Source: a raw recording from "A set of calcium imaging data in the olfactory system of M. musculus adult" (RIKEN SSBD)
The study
In vivo two-photon GCaMP imaging of the adult mouse olfactory system, from sensory neurons to mitral/tufted cells, comparing activity during nasal airflow (natural breathing, artificial sniffing or continuous flow) and during odors at several dilutions.

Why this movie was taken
It is one trial of a series with valeraldehyde or benzaldehyde (1:100) under periodic or continuous airflow. This trial is labelled valeraldehyde 1:100 with periodic airflow, one artificial sniff per 0.6 s (odor, dilution and airflow inferred from labels; sniff period also from the series' signals). Filmed: olfactory bulb mitral/tufted cells, inferred to be dendrites in glomeruli; GCaMP variant not recorded. Both panels show the same 509 x 24 µm strip, 0.66 µm per pixel. Top, gray: fluorescence, lightly smoothed. Bottom: dF/F against the mean of 47-52 s, 4 µm blur; black no change, red +30%, yellow +80%, white +150% or more, blue -25%, cyan -50%. Frames are 0.106 s apart, each the mean of 3 scans, covering 47.0-68.8 s of a 76 s recording. Stimulus times are not recorded; onset near 54 s is inferred from sampled trials of the series. No motion or bleaching correction; detector offset not subtracted. The trial was not chosen for its content and may be uneventful.

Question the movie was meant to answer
Does fluorescence change along the strip during periodic airflow and around the inferred odor time, and if so where, when and in which direction?

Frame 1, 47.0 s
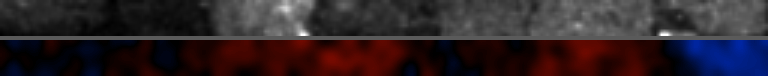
The strip crosses the glomerular layer of an adult mouse's olfactory bulb, where the GCaMP signal probably comes from apical dendrite tufts of mitral and tufted cells. Patches of differing resting fluorescence, roughly 60 to 85 µm wide, fit neighbouring glomeruli (median diameter about 78 µm in the adult mouse [PMC12686850]), though brightness also depends on how much indicator each tuft expresses. From other work, each glomerulus collects axons of sensory neurons expressing one odorant receptor; their glutamate excites the tufts, calcium enters, and periglomerular and other interneurons shape or suppress the response. Airflow alone can drive this circuit, because sensory neurons can respond to mechanical force and sniffs evoke glomerulus-specific oscillations in the output cells [PMC12506969]. The trial asks how tufts paced by one artificial sniff every 0.6 s respond when valeraldehyde is added, inferred near 54 s.

At 47.0 s, before the inferred odor, the glomeruli are not all in the same state. Calcium in the tufts at one end of the strip sits about 12% below its own 47–52 s mean, while two broad central regions are modestly above theirs, by up to about 10%, and the opposite end is near its mean. Because that mean averages over many sniffs, the low glomerulus may be between sniff-driven peaks rather than inhibited; one frame cannot separate these, or a slow drift.

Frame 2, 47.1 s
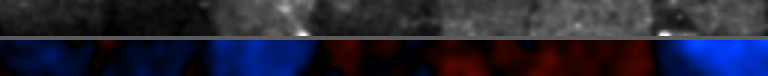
Calcium falls in some glomeruli but not in others. The tufts at the end that was already low sink further, from about −12% to about −21%, with parts of the tuft region near −25%. The brightly resting glomerulus left of centre flips from modestly above its mean to about −11% in 0.1 s, and the two dim glomeruli beyond it dip slightly. Much of the central-right tissue stays above its mean.

The drop stops near the bright glomerulus's own borders, and bright spots keep their places, which favours a change shared by that glomerulus's tufts over sideways movement; a small focus shift remains possible. The tufts are probably between sniff-driven inputs, clearing calcium as sensory drive wanes, with the end glomerulus falling earlier than the bright one. Active inhibition could also contribute. Rebounds repeating every 0.6 s would support sniff pacing; two frames cannot show that.

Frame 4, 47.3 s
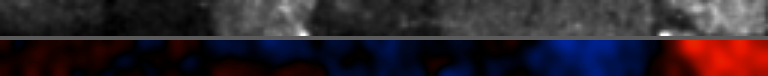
Calcium rises abruptly in the end glomerulus, so its low state was a trough between bursts of input, not lasting suppression or slow drift. Its tufts begin recovering at 47.2 s, then jump to nearly +30% by 47.3 s. A rise this fast, filling the tuft region together, fits synchronous glutamate release from sensory axons, probably driven by a new sniff's airflow since the odor is not yet expected.

The bright glomerulus left of centre follows a later course: it reaches its low, about −25%, at 47.2 s and is back near its mean one frame later. The central-right glomerulus beside the end tufts instead slips to about −8% as they rise, while its other neighbour stays near its mean. These opposite, staggered changes argue against a whole-strip brightness or focus shift. The glomeruli probably peak at different phases of the same sniff, through differing sensory latency or local inhibition; repeats at 0.6 s are still needed to show pacing.

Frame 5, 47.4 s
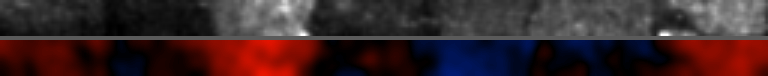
The glomeruli are being recruited one after another: the bright glomerulus left of centre now surges from near its mean to about +20%, about one frame after the end glomerulus made a similar jump. The end tufts have already begun to fall, to about +17%, or two-thirds of their peak. The farthest dim glomerulus, at the opposite end, also rises modestly, to about +7%. Sensory axons probably deliver their bursts to these glomeruli at slightly different times within one sniff, though a lag of about 0.1 s is close to the frame interval.

The central-right tissue separates into two domains: the part beside the end glomerulus recovers from its dip to its mean, while its neighbour sinks to about −6%. Different courses on either side of a thin dark seam fit two glomeruli. Their troughs may be gaps between inputs, with lateral inhibition from active glomeruli also possible. A second burst near 47.9 s in the end tufts would support 0.6 s pacing.

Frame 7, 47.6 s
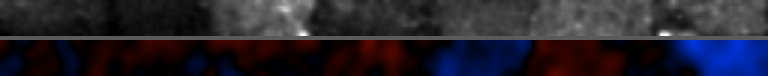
Calcium clears from the glomeruli in the order they were recruited. The end tufts pass through their mean at 47.5 s and reach about −17% by 47.6 s, still falling and not yet at the low of about −21% they showed at 47.1 s. The bright glomerulus left of centre drops more slowly at first, to roughly +18%, then almost to its mean, so it still lags by about a frame. Both have now completed a rise and most of a fall. The end tufts have spent 0.5 s since their last low without reaching the next, which is compatible with 0.6 s sniffs, though one cycle does not prove pacing.

Sensory release has probably waned, letting pumps and buffers lower calcium; GABA from periglomerular cells may shorten the burst, but a fast indicator could suffice. The domain next to the end glomerulus rises slightly above its mean as the end tufts sink, while its other neighbour stays below, supporting two separate central-right glomeruli with different phases.

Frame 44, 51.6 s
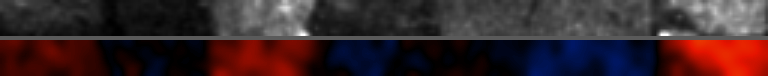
The glomeruli are still cycling before the inferred odor time, and the repeat now supports sniff pacing. Calcium in the end tufts is high at 50.9 s, lowest at 51.3 s and high again at 51.6 s, and the cycles between 47.6 s and now repeat every 0.60 s. Their swing, from about −22% to nearly +30%, resembles that near 47 s, with no clear baseline drift. In a trial with continuous airflow the same tufts barely swing before odor, so the rhythm follows the air pulses.

The bright glomerulus still follows about a frame later, and the farthest dim one rises and falls with it more weakly. This preserved order suggests that each sniff drives sensory axons at glomerulus-specific latencies, probably through mechanosensitivity or residual odorant. The two central-right glomeruli make only small, staggered swings: the one beside the end tufts peaks roughly 0.25–0.3 s after them, its neighbour about 0.1 s later still. Being lower when the end tufts are high fits lateral inhibition, but a later, weak sensory input would look the same.

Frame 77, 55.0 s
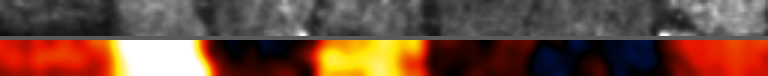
Odor input has probably reached the bulb, and it recruits glomeruli that airflow barely moved. The dim glomerulus between the bright one and the farthest one showed almost no sniff-locked swing, yet its tufts jump to about +60% at 54.9 s and to at least +150% by 55.0 s. The dim glomerulus on the bright one's other side follows about one frame later, reaching about +80%, and the farthest one rises to about +30%, above its earlier sniff peaks. Low resting signal raises these ratios and the unsubtracted detector offset lowers them, so sizes are hard to compare between glomeruli, but raw fluorescence clearly rises too, within stable glomerular borders.

The preceding sniff, peaking in the end tufts near 54.5 s, evoked only ordinary swings, so effective odor delivery probably began with this one. Valeraldehyde-sensitive receptors probably drive strong glutamate release onto selected tufts. The end tufts stay at their usual +30% peak, while the bright glomerulus, flanked by strong responders, is only returning to its mean. That is its normal lag, so it does not yet show lateral inhibition.

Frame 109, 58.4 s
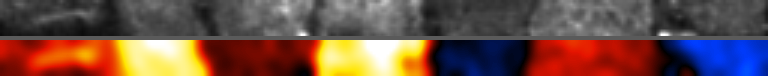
Odor input now appears sustained, and it reaches more glomeruli than the two strongest. In those two, calcium no longer returns to baseline between sniffs: their troughs stay near +65–85% or higher, and each sniff still lifts both past +150%. Sensory release probably outpaces calcium clearance, leaving a pedestal under the sniff-locked bursts. The farthest dim glomerulus responds in the same pattern, swinging between about +15% and +60%, and a thin neurite there, probably a dendrite, reaches about +90%, above its surroundings throughout the cycle. The bright glomerulus is also excited at first: its peaks reach nearly +50% and its troughs rise above its mean, then over about 3 s it sags to about +30% and −14%, probably through adaptation or growing inhibition, while its swing stays near its usual size.

The end tufts move the other way from the next sniff after odor arrival, peaking near +10% instead of +30% and dipping past −25%. Lateral inhibition could do this, as could sensory adaptation or odorant blocking of their receptors. That the bright glomerulus, flanked by strong responders, is excited instead argues against a shared focus shift and against inhibition spreading simply by proximity; in other work strong lateral inhibition comes from a few scattered glomeruli [PMC6367436]. The central-right glomerulus beside the end tufts makes larger late rises only in the latest cycles, up to about +24%; a repeat trial with this odor lacks them, so they may be chance variation. Its other neighbour stays mostly below its mean.

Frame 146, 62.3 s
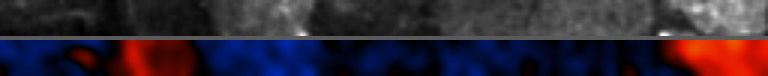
Odor drive has probably ended. The two strong responders fire their last sniff-locked burst at about 60.6 s, then fall from more than +150% to about +20–35% by 61.3 s, and the next sniffs evoke no burst. By 62.3 s one is back near its mean, while the other keeps a residual of about +11%, strongest, above +20%, along a thin process at its edge. Their sensory axons have probably stopped releasing much glutamate; the fall, with a time constant near 0.3 s, then reflects calcium clearance and indicator decay. Adaptation alone could silence them, but all odor-driven glomeruli stop together after steady bursts, and the end tufts return to nearly +30% with the very next sniff, at 61.1 s. That fits odor removal better and shows their earlier reduction was reversible.

Airflow still paces the bulb, with end-tuft highs at about 61.7 and 62.3 s, but not all glomeruli have reset. The bright glomerulus still lags, yet its peaks, near +30% during odor, now barely reach its mean and its troughs fall to about −34%; the farthest dim one sits near −10% with its sniff rhythm almost lost. Lingering inhibition, depleted sensory release or hyperpolarization after firing could explain this. Bleaching or drift could contribute, but strip-wide loss is unlikely given the recovered end tufts.

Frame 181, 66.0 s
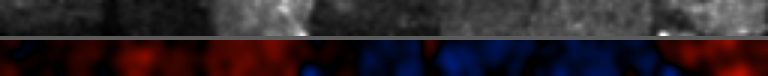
The glomerular layer has largely returned to its pre-odor, sniff-driven state. The bright glomerulus, whose peaks barely reached its mean at about 62 s, now climbs to about +10%. Its troughs still reach about −30%, against −23% before odor, so its swing is again nearly as large as before odor but sits about 10% lower. This recovery within about 4 s argues against bleaching as the cause of the lost peaks and fits a temporary after-effect, such as inhibition or reduced sensory release wearing off. The lower baseline may be what remains of it.

The farthest dim glomerulus again rises above its mean weakly alongside the bright one. The former strong responders stay near their means, one still modestly raised, by about 8%, with only a hint of a sniff-locked rise, so odor has probably not returned. The end tufts keep cycling between about −20% and +30%, still leading the bright glomerulus. Both central-right glomeruli rise to about +7–11% while the others are low, so their late phase outlasts the odor and probably reflects airflow-driven delayed input or lateral inhibition.

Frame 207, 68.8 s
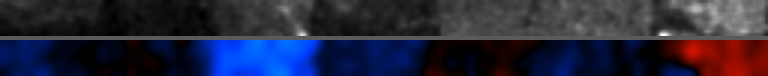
The glomeruli end the movie in a steady relay paced by airflow, with no sign that the odor returns. The end tufts jump to about +32% at 68.3 s, sink to about −21% by 68.7 s, then rebound to about +17% in one frame, fitting synchronous glutamate release followed by slower calcium clearance. The bright glomerulus peaks a frame later, then the small central-right rises follow one after the other, the one beside the end tufts first. That one is already falling at 68.7 s, while the end tufts are lowest, which weakens inhibition from them as its sole pacemaker and favors late sensory input.

The strong responder that was still raised at 66.0 s is now near its mean, so its odor after-effect has probably cleared; the other sits slightly below. The bright glomerulus still troughs near −30%, below its pre-odor −23%, so long-lasting inhibition, local bleaching or a small focus drift remains possible there.

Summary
In the glomerular layer, sensory axons sharing one receptor release glutamate onto mitral/tufted tufts, and the GCaMP signal probably reports the resulting calcium entry. Before odor (47–54.8 s), each artificial sniff drove a relay. The end tufts cycled between about −22% and nearly +30% every 0.60 s, the bright glomerulus followed about a frame later, and the two central-right glomeruli swung weakly, about 0.27 and 0.40 s after the end tufts. From 54.9 s, two dim, nearly silent glomeruli were strongly recruited, one about a frame before the other, past the +150% display limit. The farthest glomerulus joined them, and the bright one was lifted to nearly +50% before sagging. The strong responders fired ten bursts on a raised pedestal until about 60.9 s, then the earlier one dropped to about +35% within about 0.4 s, with a tail fading by about 65 s. Meanwhile the end tufts' peaks shrank. Sensory release in selected glomeruli probably outpaced calcium clearance. Afterwards the airflow relay persisted, although the bright glomerulus sat about 10% lower, with troughs near −30%.

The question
Yes: fluorescence changes both with airflow and around the inferred odor time. Airflow responses are rises and falls at glomerulus-specific phases throughout the pre-odor period, and they vanish before odor in a continuous-airflow trial. The strong response lasts from about 54.9 to 61 s. Two dim glomeruli rise past +150%, the farthest one swings between about +15% and +60%, and the bright one peaks near +50%, then +30%, before dipping afterwards. The end tufts' peaks fall to about +10% from 55.7 s and recover at 61.1 s, as soon as the bursts stop. The movie answers where, when and in which direction clearly, but cause only partly: odor timing and identity are inferred, the largest responses saturate the display, and low resting signal and the unsubtracted offset make sizes hard to compare. A repeat trial shows the same pattern of excitation, reduction and after-dip.

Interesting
1. Calcium in the early strong responder falls in two steps: a rapid drop near 61 s (time constant about 0.3 s), then a tail of about 4 s without clear sniff bursts. The tail is strongest along a thin process at the glomerulus's edge, also in the repeat trial. Lingering odorant or slow dendritic calcium clearance could explain it. I am confident of the tail, unsure of its source. Test: image sensory-axon glutamate release alongside tuft calcium.

2. The end tufts' airflow response shrinks reversibly during odor while the bright glomerulus is excited, suggesting selective lateral inhibition, or odorant antagonism at their receptors, known from odor mixtures [PMC7335155]. The decrease is clear and repeats; benzaldehyde also suppresses these tufts, lastingly, in another trial. The mechanism is not clear. Test: compare sensory-axon calcium with tuft calcium, then block GABA receptors locally.

3. The bright glomerulus, excited by odor, loses its peaks afterwards, then regains part of them (to about +10%) by 66 s. This could be slow inhibition or presynaptic depression. A dip below baseline after odor also appears in the three other trials examined, so a real after-effect is likely, though a small focus drift could add to it. Confidence is fairly high for the dip, low for its cause. Test: odor-free trials, longer recordings, a calcium-insensitive reference fluorophore and GABA-B blockade.

